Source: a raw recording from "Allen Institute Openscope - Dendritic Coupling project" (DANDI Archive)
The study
The authors image apical dendrites and cell bodies of pyramidal neurons together in awake mice, to ask whether their coupling depends on how well visual input matches predictions. Mice are habituated to Gabor-patch sequences and natural movies, whose patterns are violated in later sessions.

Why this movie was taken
It is one of many recordings in the collection, not chosen for what it shows, and has no pattern violations. Female mouse 655042 (Cux2-CreERT2;Camk2a-tTA;Ai93, 98 days old), head-fixed and free to run on a wheel, anteromedial visual area. Layer 2/3 pyramidal neurons express GCaMP6f (brighter when calcium rises with activity). Two planes are recorded simultaneously by two-photon: left, nominal 58 µm, aimed at apical dendrites (may include upper somata); right, nominal 158 µm, aimed at cell bodies. Bright cells can ghost at the same spot in the other panel. Blank screen 0 to 9.8 s; then 'rotate' Gabor sequences to 50.1 s (four 0.3 s images, 0.3 s blank, every 1.5 s). Mean running speed per 2.5 s is 15 to 66 cm/s. Recorded at 9.5 Hz, motion-corrected and denoised by the authors; three raw frames are averaged per movie frame (about 0.3 s), blurring faster events. Panels are shrunk, with separate fixed contrast, gamma 0.7. Scale not recorded; orientation may be rotated or mirrored.

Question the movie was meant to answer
Does fluorescence in either plane change over time, where, and with any relation to the visual stimulus, running or the other plane?

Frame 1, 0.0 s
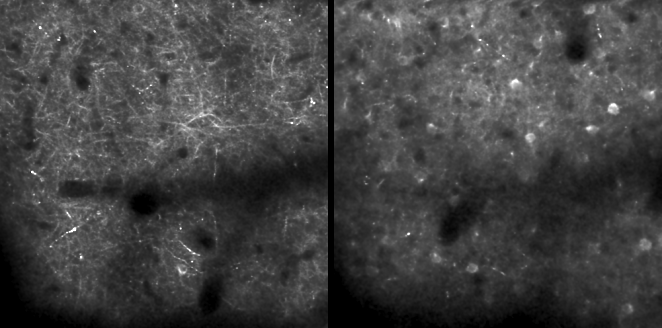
Layer 2/3 pyramidal neurons of a higher visual area are filmed at two depths: their apical dendrites branch near the cortical surface, and their cell bodies lie roughly 100 µm below. In such neurons generally, basal and perisomatic synapses receive much of the feedforward and local input, while apical tufts collect more long-range feedback. Spikes can travel back into the dendrites, and dendritic events can boost firing, so the two compartments may be coupled or act partly alone. GCaMP6f reports calcium entering during spikes in the soma, and during back-propagating or local events in dendrites. The experiment asks whether this coupling depends on visual prediction; this session, without violations, gives the expected-stimulus baseline.

The screen is blank, so any activity now is spontaneous or linked to running. The superficial plane holds a dense mesh of fine processes, with a few bright, beaded segments that could be dendrites or axons. In the deeper plane a handful of somata stand out, several with a brighter rim around a dimmer centre, as expected when GCaMP is largely kept out of the nucleus. Most other cells are faint, probably quiet or weakly expressing; one frame cannot separate calcium from expression level. Blood vessels, which lack the indicator, leave dark gaps, and a broad surface vessel probably shades the tissue beneath it.

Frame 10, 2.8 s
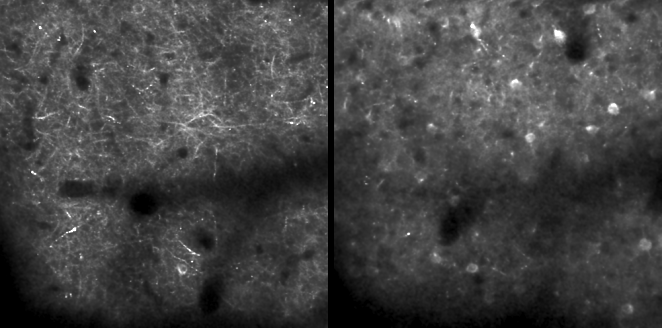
Two layer 2/3 neurons become active without any visual stimulus. In the deeper plane, two somata that were barely visible, one of them beside the dark vessel, brighten between 1.9 and 2.5 s and are brighter still at 2.8 s. A rise this fast and local fits calcium entering through voltage-gated channels during a burst of spikes; motion or a change in focus would have shifted their neighbours too. Short processes just beside the other cell also brighten, probably its own dendrites. The previously bright somata hold steady, so their brightness probably reflects expression or resting calcium more than current firing.

At 2.8 s a few thin, separate segments in the superficial plane light up too, probably apical branches. They do not lie at the positions of the active somata, so ghosting is unlikely. Back-propagating spikes or local dendritic events could explain them, but no continuous branch links them to either soma. With the screen blank, the drive is internal or related to running; these frames cannot say which.

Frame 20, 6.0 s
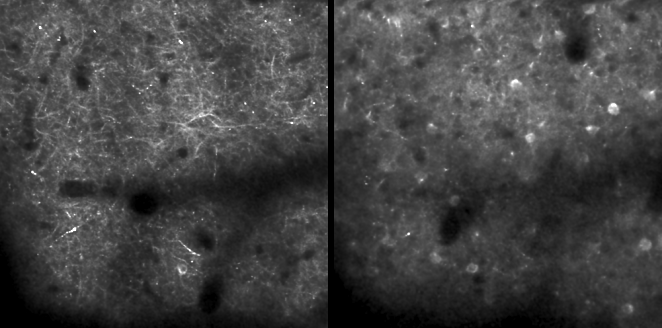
The two active layer 2/3 neurons have largely stopped their burst, and calcium is being cleared from their cytoplasm. Both somata have lost most of their added brightness by 3.5 to 3.8 s, and the processes beside one of them fade as well. This supports a brief spike burst, with pumps and exchangers removing calcium while GCaMP6f unbinds it. Both cells brighten again around 5.0 s, to only about a third of their earlier rise, and are dim by 6.0 s, so they probably fired a few more spikes. The consistently bright somata hold steady, so the decline is specific to the cells that fired.

The superficial branches do not simply scale with these somata. A forked segment and a companion farther along, both lit at 2.8 s, fade and then return at 5.0 s almost as strongly as before, together with a small punctum in the deeper plane. Two other branches that shared the first event hardly respond. Each branch may therefore belong to a different cell, or have its own threshold for amplifying weak firing; no traced branch settles which. The screen remains blank, so this activity is not a response to the Gabor patches.

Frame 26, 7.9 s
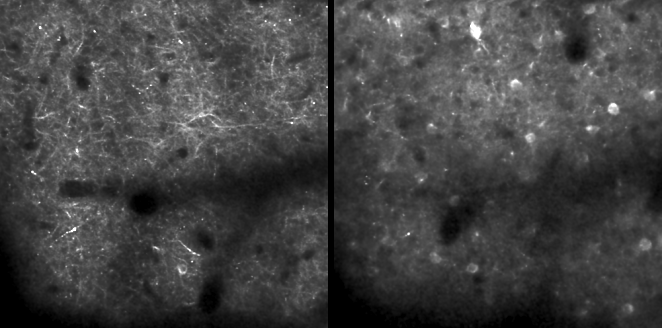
A layer 2/3 neuron fires what is probably a strong burst of spikes. Its soma, almost invisible at 7.3 s, is very bright by 7.6 s and still bright at 7.9 s. Processes leaving it brighten in the same step, probably proximal dendrites whose own calcium channels open as spikes spread into them. The steadily bright somata nearby do not change, so a shift of focus is unlikely. This is the cell flanked by active processes at 2.8 s, firing again, and more strongly; the cell beside the vessel brightens only briefly, at 6.9 s.

Many superficial branches on both sides of the broad vessel brighten at 7.6 to 7.9 s, and several are the ones that lit with this cell at 2.8 s. Two of them responded to both strong bursts but barely to the weak firing at 5.0 s, as expected of a tuft that needs a strong burst for spikes to invade it. They are the best candidates so far for dendrites of this neuron, although shared input or arousal could recruit them together and no connection is visible. The forked segment also lights, but less than at 2.8 and 5.0 s. The screen is still blank, so the Gabor patches did not trigger this.

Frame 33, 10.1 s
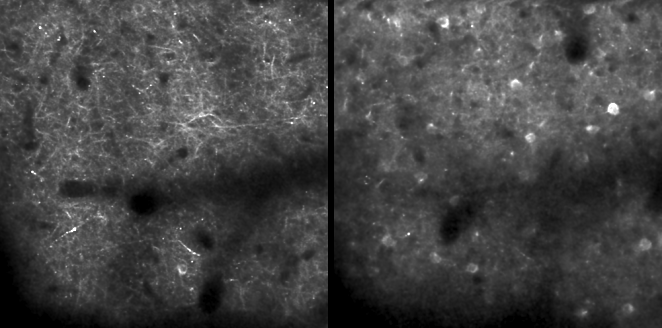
Several layer 2/3 neurons begin firing just as the first Gabor patches appear, while the earlier burst has ended. The soma that was bright at 7.9 s dims at 8.2 s and has almost vanished by 8.5 s, along with its proximal processes, as expected when spiking stops, calcium is extruded and GCaMP6f unbinds it. The deeper plane then stays mostly quiet until 9.8 s, when the cell beside the round vessel brightens briefly.

At 10.1 s, the first frame clearly after stimulus onset, at least three widely separated somata that were faint at 9.8 s brighten together. A consistently bright soma above the vessel shadow rises clearly too, after a slight increase from 9.5 s. The timing fits feedforward visual drive, but similar bursts occurred on the blank screen. Running also slows around this moment, from a mean of about 50 to 22 cm/s, so one onset cannot separate vision from coincidence or a change in behavioural state.

The superficial branches lit at 7.9 s have mostly faded, but other scattered processes begin to brighten at 10.1 s, more weakly than the somata. Dendrites are therefore joining in, although none can be traced to a firing cell.

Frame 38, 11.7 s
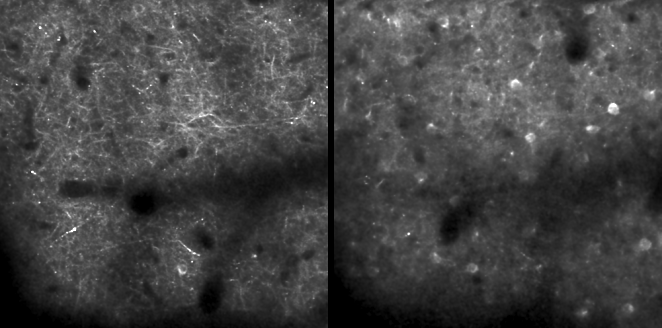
The first Gabor sequence is accompanied by staggered firing in a few layer 2/3 neurons and by a burst of dendritic activity near the surface, and most of that calcium is cleared by the time the second begins. In the deeper plane, a soma far below the broad vessel's shadow fades from 10.4 s and is nearly gone by 10.7 s. A cell near the opposite edge brightens further at 10.4 s and falls by 11.3 s, while another soma peaks only around 10.7 to 11.0 s. These offsets suggest the cells do not share one brief drive; they may prefer different images in the sequence, or be firing for unrelated reasons.

In the superficial plane, a long upright branch and several scattered short segments peak at 10.4 s and have mostly faded by 11.3 s. Some follow the time course of the soma near the opposite edge closely, so they could be its apical branches or dendrites sharing its input. Most lie well away from that soma's position, so ghosting cannot explain them, but no continuous process joins them.

The second sequence starts at about 11.3 s, yet no comparable group of somata has risen by 11.7 s. This weakens a simple onset response, although adaptation, or a special response to the first pattern after a long blank, remains possible.

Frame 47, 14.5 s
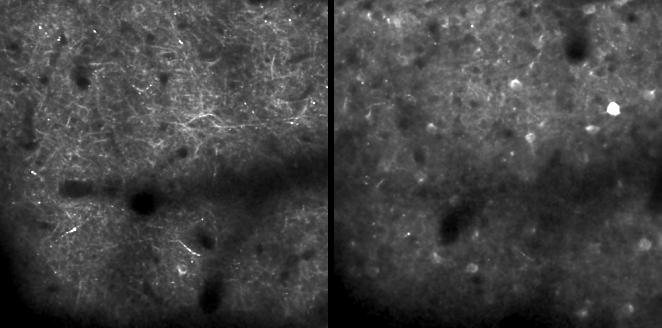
A large part of an apical tuft becomes active, and later a steadily bright soma fires, with nearly two seconds between them. In the superficial plane, at least four short segments strung along one path beside a small vessel brighten by 12.6 s, peak at 12.9 s and are dim by 13.6 s. They probably belong to one dendrite weaving through the plane, taking in calcium as a unit through a back-propagating burst or a dendritic spike. Two branches near the far edge brighten briefly at 12.9 s, and a segment beside a different vessel follows at 13.6 s. No soma shows a matching strong rise, so the parent cell probably lies outside the deeper plane, or the event stayed in the dendrite. It was already well under way at 12.6 s, so the third onset near 12.8 s probably did not cause it.

In the deeper plane, the bright soma above the vessel shadow, near its usual level through 13.9 s, is so bright by 14.5 s that its internal texture is lost, while its neighbours do not change. High resting brightness may still reflect expression or baseline calcium, but this cell remains responsive. The fourth sequence starts at about 14.3 s, so visual drive is possible; it did not jump after the second or third onset. No clear dendritic surge accompanies this burst.

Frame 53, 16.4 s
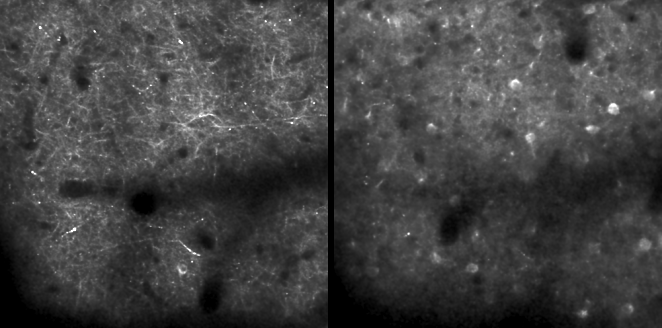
The strongly firing layer 2/3 neuron stops or slows its spiking and clears its calcium, returning to its pre-burst level by 16.4 s. Its soma is still saturated on the display at 14.8 s, regains visible texture at 15.1 s and then dims more gradually, while its bright neighbours stay nearly constant. Earlier bursts in other cells lost most of their signal within about 0.6 s. The longer tail here could reflect a larger calcium load, stronger buffering by abundant GCaMP6f, or some continued spikes; clipping hides the start of the fall. The fifth Gabor sequence begins at about 15.8 s without a renewed jump in this cell, so a response to every onset is unlikely.

In the superficial plane, a thin beaded process below the large dark vessel becomes visible around 15.1 s and persists, so a dendrite or axon there may be active. It appears as the soma declines and lies far from its position, so nothing here shows coupling between them. Most other apical branches hold steady.

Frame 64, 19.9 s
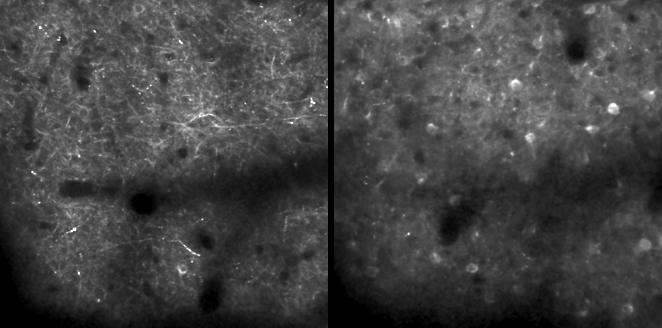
Most layer 2/3 cell bodies stay near their previous calcium level, while a small patch of superficial neurites becomes active. Close to one edge of the superficial plane, a tight cluster of puncta emerges around 17.7 s, is clear by 18.6 s and persists at 19.9 s. The same cluster was bright when the recording began and faded over the first six seconds, so this is a return of activity at one site. Its beaded form suggests axonal boutons or varicosities on a thin dendrite. A steady soma lies at nearly the same position in the deeper plane, so the cluster could belong to that cell's apical branches. Ghosting is unlikely, because the soma neither brightens with the puncta nor shares their shape. By 19.9 s, the thin process below the large dark vessel also shows more clearly, toward the already bright segment beside it.

In the deeper plane, the soma that fired at 14.5 s holds at or slightly below its pre-burst level, so its brightness now reflects its high baseline, from strong expression or resting calcium, and not leftover calcium from the burst. A soma near the far edge dims by 18.6 s. Sequences begin at about 17.3 and 18.8 s, but neither recruits a common group of somata, further weakening a population-wide onset response.

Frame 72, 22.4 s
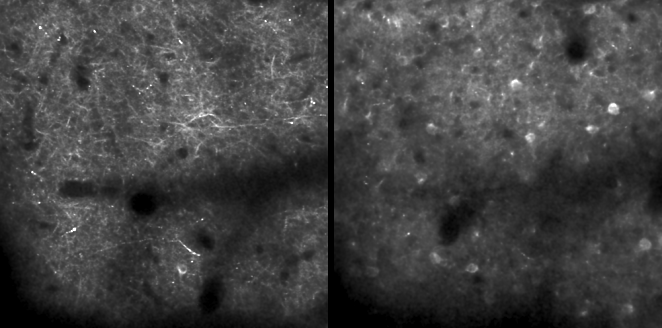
Layer 2/3 activity stays sparse, and the cluster of superficial neurites partly quiets down. Its puncta near the edge of the plane are brightest around 19.2 s, then weaken, but keep roughly half of their added signal at 22.4 s. Calcium is probably being cleared from these boutons or varicosities as their spiking or local input slackens without stopping. Having stood out for several seconds, they were probably driven repeatedly, because one brief event would usually fade sooner with GCaMP6f. The soma beneath them does not dim in step, so the frames still give no sign of coupling.

In the deeper plane, the soma that fired at 14.5 s brightens slightly at 20.2 to 20.5 s, just after the sequence starting near 20.3 s, and then returns to its high resting level. A compact source beside the elongated vessel flickers at 22.1 s, soon after the next onset near 21.8 s. Both rises are small and no group of somata or apical branches joins them. Regular, unviolated sequences may drive few of these neurons at a time, or their responses may be too small or brief to see here.

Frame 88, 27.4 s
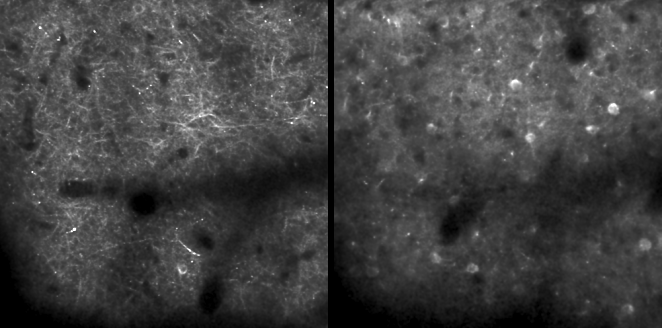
The bright layer 2/3 neuron that fired at 14.5 s fires again. At 23.3 s its soma, above the vessel shadow, saturates the display; it regains its texture by 24.0 s and stays near its resting level to 27.4 s, while neighbouring bright somata hold steady. This quick return suggests that the longer tail after 14.5 s came from more spikes or a larger calcium load, and that the cell does not clear calcium slowly in general.

The soma is unchanged at 23.0 s and bright in the first frame after the sequence onset near 23.3 s, so visual drive within a few tenths of a second is possible. Its rises at 10.1 and 14.5 s, and the weak one near 20.5 s, also came soon after an onset. The sequences near 24.8 and 26.3 s evoke no such jump. In a related experiment each sequence takes a randomly chosen mean orientation (PMC10192216); if that holds here, a tuned cell would answer only some sequences. A few coincidences cannot prove this.

In the superficial plane, a segment of the chain that lit at 12.9 s brightens at 23.3 s and then fades. This soma was silent during the earlier event, so the branch does not simply follow it. The cluster of puncta near the edge brightens again around 25.5 s.

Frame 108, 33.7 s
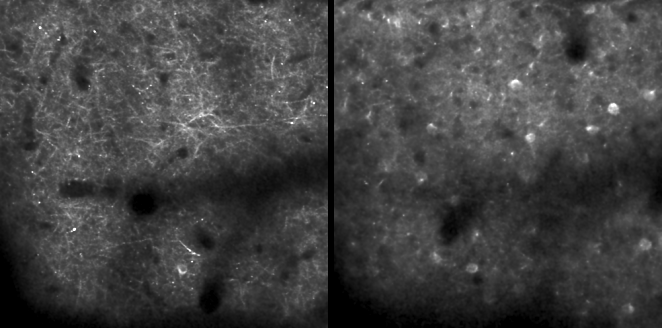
Most layer 2/3 cell bodies fire little that is detectable here, while a few fine neurites in the deeper plane become briefly active. Near the small round vessel, one punctum brightens by 29.6 s. By 30.6 s two more stand out close by, and all three have faded by 31.5 s. They are probably boutons on a local axon or varicosities on a thin dendrite, filling with calcium during a short run of spikes or local input. No similar puncta appear at that position in the superficial plane, so ghosting is unlikely.

The first punctum follows the sequence starting near 29.3 s, but the group fades despite a new sequence near 30.8 s, so reliable visual drive is not shown. The steadily bright somata nearby, including the cell that fired at 14.5 and 23.3 s, stay close to their earlier levels. In the superficial plane, the curved process beside a vessel is somewhat dimmer by 33.7 s, probably as its activity wanes, with no matching somatic change.

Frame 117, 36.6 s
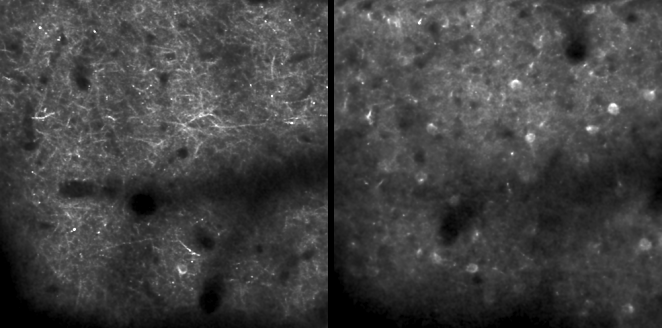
Neurites at both depths become active together, about two seconds after a brief event in a compact source. That source, beside the elongated vessel in the deeper plane, flashes at 34.4 s and has largely faded by 34.7 s; it is probably a small part of a soma or a thick process in cross-section. In the superficial plane, a forked segment and a companion farther along are barely visible at 35.9 s and bright by 36.6 s. These are the branches that lit at 2.8, 5.0 and 7.6 s, so the same dendrites are being recruited again. They probably take in calcium through voltage-gated channels or NMDA receptors.

In the deeper plane, the punctum that accompanied these branches before brightens with them. A short upright process at almost the same lateral position as the fork also brightens. It stayed dark when the fork lit equally strongly in the blank period, so it is not an optical copy of the fork. For the same reason it is not simply a trunk that always fires with these branches; it may belong to another cell.

The two somata that fired alongside these branches early on stay silent here. A local dendritic event, shared input or spikes in an unseen parent cell would therefore fit better than back-propagation from either soma. The events come late in the sequence that began near 35.3 s, so they are not a prompt onset response.

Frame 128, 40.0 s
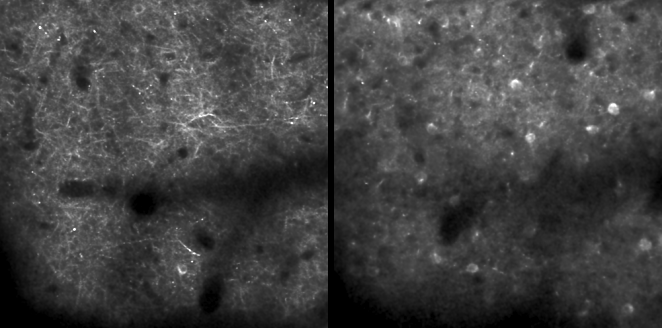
The dendritic event shared across depth was brief, and calcium is cleared from the active neurites almost as soon as it entered. In the superficial plane, the forked segment and its more distant companion, both bright at 36.6 s, fall close to their surroundings by 37.2 s, and the upright process in the deeper plane dims in the same step. Thin dendrites have a high surface-to-volume ratio, so pumps probably empty them quickly once a short burst or local event ends; a long plateau would have lasted longer. The matched decline supports a common event, and brief tissue movement is unlikely, because the neighbouring mesh and somata stay stable. No soma visibly joins in, so the parent cell remains unknown.

The deeper plane is not silent afterwards. At 38.8 s two rows of puncta light together, one just beside the round vessel and one nearer the middle, and both weaken by 39.4 to 40.0 s. Their beaded, aligned form suggests boutons along local axons, firing late in or just after the sequence that began near 37.5 s or at the start of the one near 38.3 s. Somata and apical branches show no matching change. The fork and its companion do not recur late in the next two sequences, which weakens a reliable preference for a later image.

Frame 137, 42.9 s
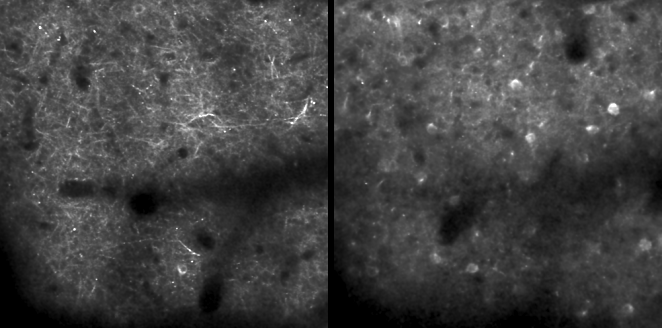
Two layer 2/3 somata and an apical dendrite become active, but not together. In the deeper plane, the steadily bright soma above the vessel shadow, the one that fired at 14.5 and 23.3 s, flares at 41.6 s and is already dimming by 41.9 s. A fainter soma far below the vessel shadow brightens in the same frame; these two also rose together at 10.1 s, so they may share a drive.

Near the edge of the superficial plane, the cluster of puncta seen at 17.7 s brightens again from 40.3 s and is strong by 41.0 s. The thick branch beside it lights strongly only at 42.2 s. A forked process farther away brightens in the same step but fades sooner. Both branches also lit briefly at 12.9 s, so they may belong to one tuft or share input. The separate forked pair from 36.6 s flickers weakly at 40.3 s.

Spikes back-propagate within milliseconds, so a lag of about 0.6 s argues against the somatic burst directly driving the thick branch. A local dendritic event, or spikes in an unseen cell, fits better. The puncta could be boutons or spines, but their earlier rise does not prove they drove it.

The somata rise soon after the onset near 41.3 s and the branch late in that sequence, while running is slow, about 18 cm/s; most earlier sequences evoked neither.

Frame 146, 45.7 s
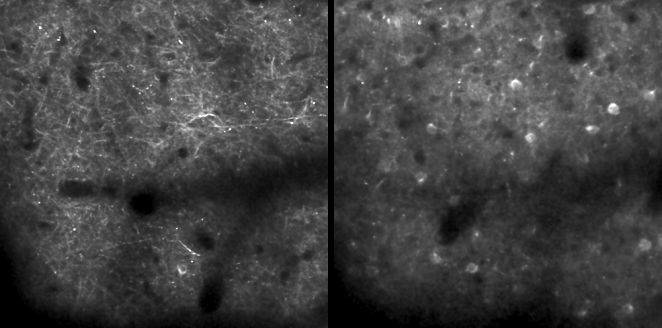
The apical branch that became active at 42.2 s slowly clears its calcium, the bright soma fires again, and several separate boutons or varicosities become active. The branch is still bright at 43.5 s, weaker by 44.1 s and close to its surroundings by 45.7 s. The dendritic event at 36.6 s faded within about 0.6 s, so this one probably loaded more calcium, lasted longer, or occupied a thicker dendrite with less membrane per volume.

The soma that flared at 41.6 s brightens again at 44.4 s, by roughly two thirds as much, and is near its resting level by 45.1 s. This comes in the first frames after the onset near 44.3 s, and the sequence between these two rises evoked none, so any visual response is selective or unreliable. The branch keeps fading meanwhile and does not follow the soma.

Small groups of superficial puncta light between 44.1 and 44.8 s; some persist to 45.7 s. In the deeper plane, groups of puncta become bright at 45.1 to 45.4 s, and one has largely faded by 45.7 s. That group lies almost below a superficial pair, but its later onset, offset position and faster decay argue against ghosting.

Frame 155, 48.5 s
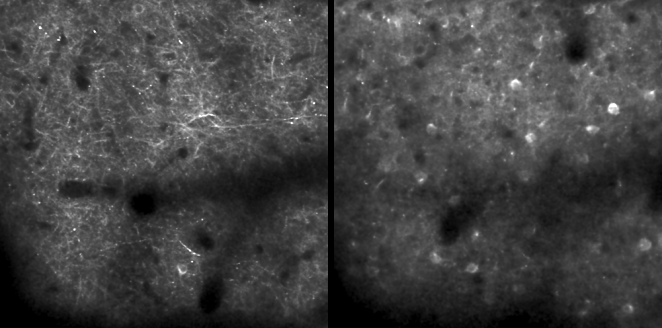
Layer 2/3 activity is sparse but not absent: three cell bodies fire brief, staggered bursts. In the deeper plane, a soma nearer the round vessel peaks at 46.3 s. A soma up and to one side of the elongated vessel climbs from about 46.0 s to a peak at 47.0 s, and another below the vessel's near end peaks at 47.3 s. All three have lost most of their added signal by 47.6 s. Each probably fired a few spikes, whose calcium was quickly extruded. Their staggered timing argues against one shared drive, and the last was already rising at 47.0 s, before the onset near 47.3 s, so it is not a response to that onset. The compact source on the vessel's other side, seen at 34.4 s, flashes again at 48.2 s.

In the superficial plane, the apical branch that lit at 42.2 s loses its remaining signal by 48.5 s, completing its slow recovery, and most of the nearby puncta weaken too. A separate small pair of puncta is bright from 46.3 to 47.0 s and overlaps with the somatic bursts, but nothing links it to any of these cells. Somatic firing thus again occurs without a clear dendritic partner, although the tufts may lie outside the plane.

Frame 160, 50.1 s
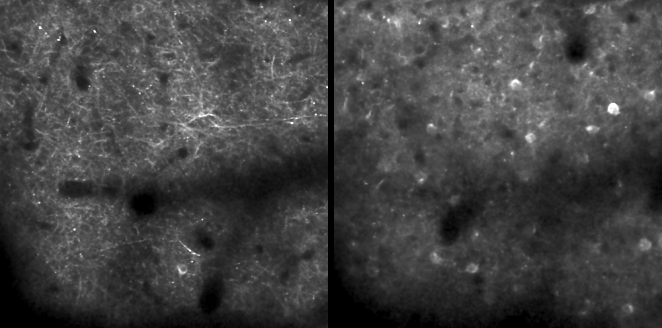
Layer 2/3 stays mostly quiet through the last Gabor sequence, with calcium falling in one small source and rising again in one familiar neuron. In the deeper plane, the compact source beside the elongated vessel, still slightly raised at 48.5 s, is back to its earlier level by 48.9 s. The soma on the vessel's other side that fired at 47.0 s stays low, so its burst is over.

The steadily bright soma above the vessel shadow, the one that flared at 41.6 and 44.4 s, has brightened gradually since about 47 s and steps up again at 50.1 s, losing internal texture. This is probably the start of another burst, though one frame cannot confirm it. It comes late in the sequence that began near 48.8 s and just before the next would start, so it is not a prompt onset response, unlike most of this cell's earlier rises.

One superficial punctum near the edge stands out from about 48.5 s; apical branches show no clear matching change. Over the recording, firing is sparse and irregular, with no reliable group response to sequence onset and no proven soma–dendrite pair. Faster running brought no extra activity: the fastest stretch, between about 27.5 and 40 s, was among the quieter ones.

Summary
Layer 2/3 pyramidal neurons take in calcium through voltage-gated channels when they spike, and their dendrites do so during back-propagating spikes or local events. GCaMP6f reports both. On the blank screen, two faint somata rose together at 1.9 to 3.2 s. One of them fired again, more strongly, at 7.6 to 7.9 s, with its proximal dendrites, and had almost vanished by 8.5 s as its calcium was cleared. Several superficial branches lit with both bursts. At 10.1 s, at least three separate somata brightened just after the first Gabor patches, with superficial branches peaking at 10.4 s; later onsets recruited no comparable group. The strongest superficial event, a chain of segments at 12.6 to 13.2 s, had no matching soma.

One steadily bright soma rose at 10.1, 14.5, 23.3, 41.6 and 44.4 s, weakly at about 20.5 s, and was rising again at 50.1 s. A cluster of superficial puncta was bright at the start, around 19, 25.5 and 41 s. A superficial fork lit at 2.8, 5.0, 7.6 and 36.6 s. A thicker branch lit at 42.2 s and recovered over several seconds. Most somata and branches changed little.

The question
Fluorescence clearly changes in both planes, in scattered somata and neurites. The planes were most active in the same frames (2.8 to 3.2, 7.6 to 7.9 and 10.1 to 10.7 s), more than chance alignment would give over the whole clip, but not after about 12 s. The brightest early somata left no copy in the other plane, so most of this is not ghosting. Two superficial branches followed both strong bursts of one soma and hardly its weak one, making them candidate partners; none was traced. Other dendritic events (12.9, 36.6 and 42.2 s) had no matching soma, and most single-cell bursts had no dendritic match.

A visual response of the population is not shown: activity was no lower on the blank screen and showed no preferred moment in the 1.5 s sequence. The one suggestive case is the bright soma, whose completed rises peaked in the first frames after an onset, though most onsets left it unchanged and it was singled out afterwards. If orientation varies between sequences, as in a related experiment (PMC10192216), a tuned cell could behave this way.

Running did not raise activity. Superficial activity tended to be lower in faster 2.5 s bins (rank correlation about −0.5), and deeper activity showed no relation; a decline over the clip could contribute. Other work reports net negative running correlations in the anteromedial area during visual stimulation (PMC8967903). Running slowed around 10 s, which confounds the first onset.

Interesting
1. The same superficial branches fired with two active somata early on, almost at full strength at 5.0 s when those somata fired weakly, and at 36.6 s when both were silent. They may belong to an unseen cell, or be driven locally. The recurrence is fairly certain, the cause is not. Tracing the branches in a depth stack, or imaging soma, trunk and tuft of one sparsely labelled cell, would tell.

2. Dendritic signals had different lifetimes: the fork faded within about 0.6 s, the thicker branch over several seconds. Local plateaus, repeated spikes or branch geometry could explain this. The difference is fairly certain, the cause is not. Faster imaging with branch diameters, or NMDA-receptor block, would test it.

3. One neuron flared repeatedly from a high baseline, mostly just after a sequence onset, whereas several others fired from near invisibility. It may combine strong expression with selective visual tuning. That one cell produced all the flares is certain; the link to onsets is only suggestive. Sorting many repeats by Gabor orientation would test it, and a calcium-independent expression marker would explain the baseline.

4. Some superficial neurites changed over tens of seconds. A beaded process bright at 0.0 and 10.1 s is reduced at 22.4 s, almost a single point at 40.0 s and barely visible at 50.1 s, while a thin process below the large vessel emerged and persisted. Slow changes in activity or modulatory state are possible, but so is slight depth drift; confidence is low. A depth stack and a second, structural fluorophore would tell.

